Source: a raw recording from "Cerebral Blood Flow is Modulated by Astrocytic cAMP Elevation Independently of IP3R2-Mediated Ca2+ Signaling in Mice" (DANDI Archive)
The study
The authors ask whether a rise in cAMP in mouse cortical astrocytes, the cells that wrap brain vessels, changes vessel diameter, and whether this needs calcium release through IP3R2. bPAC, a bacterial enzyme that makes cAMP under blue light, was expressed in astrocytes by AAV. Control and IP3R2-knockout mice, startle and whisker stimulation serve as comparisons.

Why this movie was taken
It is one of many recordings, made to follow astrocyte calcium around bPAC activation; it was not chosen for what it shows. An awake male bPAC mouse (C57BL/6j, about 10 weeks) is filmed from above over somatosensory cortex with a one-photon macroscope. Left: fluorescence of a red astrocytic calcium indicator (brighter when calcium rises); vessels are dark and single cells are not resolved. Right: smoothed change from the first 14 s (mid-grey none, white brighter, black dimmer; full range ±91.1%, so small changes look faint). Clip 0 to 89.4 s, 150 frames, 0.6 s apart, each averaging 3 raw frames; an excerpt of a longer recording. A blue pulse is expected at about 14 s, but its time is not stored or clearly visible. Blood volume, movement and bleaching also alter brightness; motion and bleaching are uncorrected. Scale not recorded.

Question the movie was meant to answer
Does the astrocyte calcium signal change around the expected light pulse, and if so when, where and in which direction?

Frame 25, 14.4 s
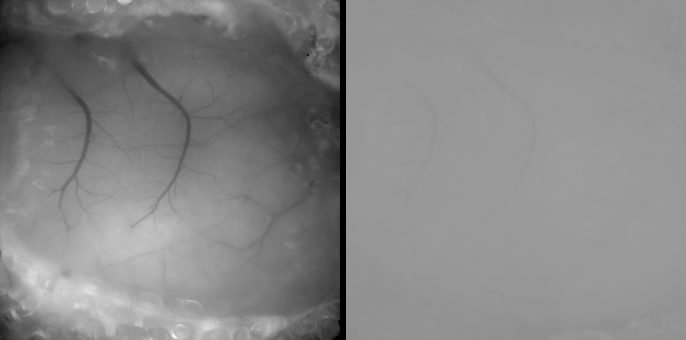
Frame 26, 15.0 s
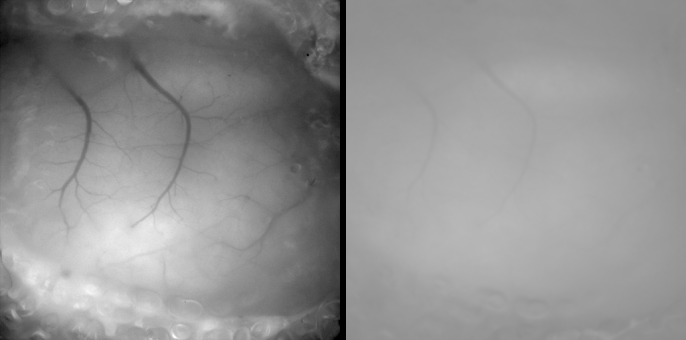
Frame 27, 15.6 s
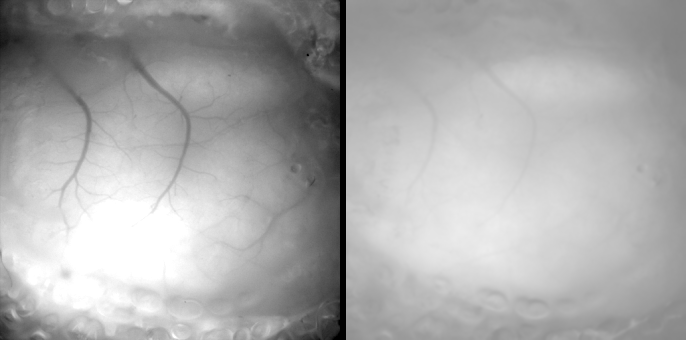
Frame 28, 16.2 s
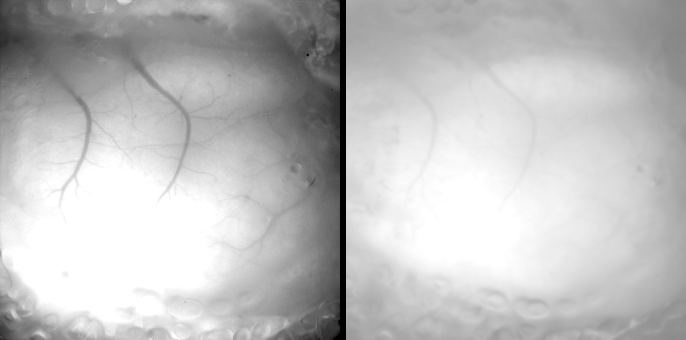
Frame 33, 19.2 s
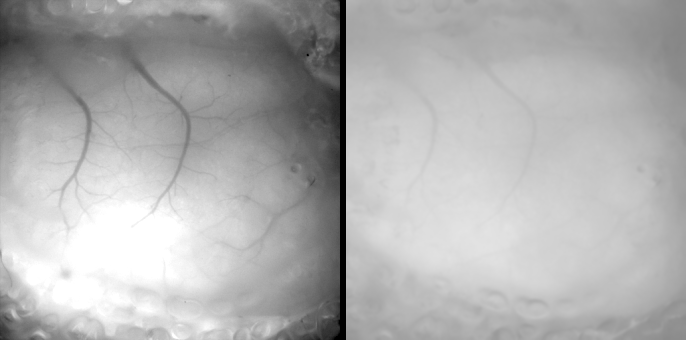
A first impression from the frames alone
Astrocyte calcium surges within about a second of the blue pulse, keeps rising after the light ends and peaks about 1.6 s later. Frames: the even flash at 14.4-15.0 s places the pulse. The cortex alone then brightens from 15.0 s, peaks near 16.8 s at about 76% above baseline on average (clipped downstream), and loses half the gain by 20.4 s. Regions reach half-peak within about 0.2 s of each other, with no front. Knowledge: cAMP/PKA can enhance IP3R2 release in other cells, and calcium-induced release can amplify it. Inference: bPAC-made cAMP alone may trigger fast, network-wide store release without a receptor agonist. The sub-second onset is quick for an enzyme-to-kinase-to-channel route, so cAMP may act on cells already holding some IP3, or by a shorter path.

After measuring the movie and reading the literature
Light-made cAMP is followed by astrocyte calcium surge
In all five recordings opened from awake mice whose astrocytes carry a light-driven cAMP enzyme, a one-second blue flash was followed within one to two seconds by a broad calcium rise across the exposed cortex, while the single control mouse opened showed almost none.

Two limits come first. The proposed mechanism could not be tested, because no knockout or drug movie was available. The cause rests on one control mouse.

What is seen is robust. Blue light drives bPAC to make cAMP in astrocytes, and calcium fluorescence rises after the pulse in 5 of 5 bPAC recordings from 4 subjects, by 19 to 63% in unclipped cortex; in the one control it rises 2.8%, although that mouse later makes spontaneous events of nearly 10%. Each bPAC response is 2.6-4.3 times the largest spontaneous event in its clip; the control's is 0.29 times.

In this movie the pulse can be placed by its leak at about 14.4-15.4 s. Without the leak, cortex is unchanged in the first 0.6 s, 13% up in the next, and 63.5% up at 16.8 s; half is gone by 20.4 s. A conservative leak model also leaves a rise in the second light frame in all five bPAC movies, 6-25% against 2% in the control. Onset by 1.2 s is therefore supported; a finer figure is not, since each frame averages 0.6 s. Regions reach half-rise within about 0.3 s of each other, finer than a frame, and all were lit together, so synchrony says nothing about spread through the network.

The evoked map matches a spontaneous event rather than leak in three movies, is ambiguous in 122 and fails to match in 000. The rim also brightens, and this mouse's signal had stepped up 8-9% before the pulse. Averaging, clipping and uncorrected bleaching could not create a rise that outlasts the light.

Startle is the serious rival, since related work saw LED-evoked dilation in control mice (PMC10487464); the weak control response argues against it, with n of 1. Indicator photoactivation fades within about a second (PMC3586699), while this signal keeps growing. I put bPAC as main cause at 0.85.

Direct IP3R2 release by cAMP alone is only one route. The nearest known result, in cultured astrocytes, has Gs-driven calcium needing adenylate cyclase and PLC and mostly depending on released ATP (PMC4169180). What remains as new is a bare cyclase, awake cortex and the latency. The authors' title and design make it likely that they plot the rise, but I could not open their paper. It is a real effect, and probably the experiment's expected readout.

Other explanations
1. Startle or sight of the LED. FOR: related work saw arterioles dilate in awake control mice under cortical LED light and suggested visual startle (PMC10487464); the evoked map here resembles a spontaneous event, which a startle would also give. AGAINST: the control shows +2.8% though it can make 9-10% events. With one control, about 0.08 as main cause; a small contribution is plausible.

2. Photoactivation of the red indicator. FOR: R-GECO1 brightens after 488 nm light, half-life 0.56-0.94 s (PMC3586699), and would also map onto indicator-bearing tissue. AGAINST: it fades once light ends, whereas this signal grows for over a second more; the control lacks it. About 0.02 as main cause; could explain the control's residue.

3. Light leak. Explains frame 25 and part of 26 only. Rejected as the surge.

4. Arousal already under way. FOR: an 8-9% step before the pulse here. AGAINST: it had levelled off (slope -0.24% per frame), and 122 and 000 surge from a near-flat baseline. About 0.3 as a modifier of size (63% here v 33.5% in the same subject).

5. Blood volume. More blood usually dims red fluorescence or changes it little (established knowledge). About 0.02.

6. Control had less indicator or response. Its spontaneous events (9.5-9.8%) lie between those of 000 (5.3%) and 122 (12.8%). About 0.05.

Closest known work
NEAREST, PMC4169180 (opened): a Gs-coupled opsin raises calcium in cultured astrocytes, needing adenylate cyclase and PLC, mostly via ATP/P2Y1. Same: light-driven cAMP signalling raises astrocyte calcium. Differs: culture, and a receptor rather than a bare cyclase. Left as new against it: a bare cyclase, living awake cortex, onset by about 1.2 s.
PMC10487464 (opened): Gq-opsin astrocyte calcium, LED through thinned skull, dilation in controls. Differs: Gq; awake macroscope data are vessels.
PMC12554215 (opened): cyclase DdPAC in cortical astrocytes; potentiation survives IP3R2 loss or CalEx; hemodynamic increases. Differs: no evoked astrocyte calcium trace in the passages read.
PMC6981284 (opened): noradrenaline raises cortical calcium fast and cAMP slowly. Differs: natural transmitter; calcium via α1 receptors.
PMC3586699 (opened): red-indicator photoactivation; used as an artefact test.
PMC13355343 (abstract only): in olfactory-bulb astrocytes β receptors triggered only cAMP responses, which speaks against a general cAMP-to-calcium rule.

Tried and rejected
Light leak as the whole signal: rejected, two frames only. Motion: rejected, at most 0.07 px here, 0.18 px in any movie. Display clipping: real, but blunts the peak; unclipped blocks give the same course. Averaging of 3 raw frames: blurs timing to 0.6 s and could shift apparent onset by up to a frame, but cannot make a rise that outlasts the light. Excerpting and missing bleach correction: bleaching would lower, not raise, the signal; it makes late tail values uncertain. Travelling front: none resolvable.

AGAINST MY READING: the first light frame keeps 5-7% after subtraction in 122, 053 and 000 (1.1% in the control), which may be uneven leak or earlier onset. The evoked map of 000 does not match its spontaneous event (-0.09) and 122's matches leak better. The control is not zero (+2.8%). The rim brightens too. This movie was not at rest before the pulse. My earlier '+24% tail at 41 s' was against the early baseline; against pre-pulse it is +11%. Right-panel half-rise times for 122 and 000 were discarded because leak distorts them. The first map script crashed after the main movie and was rerun.

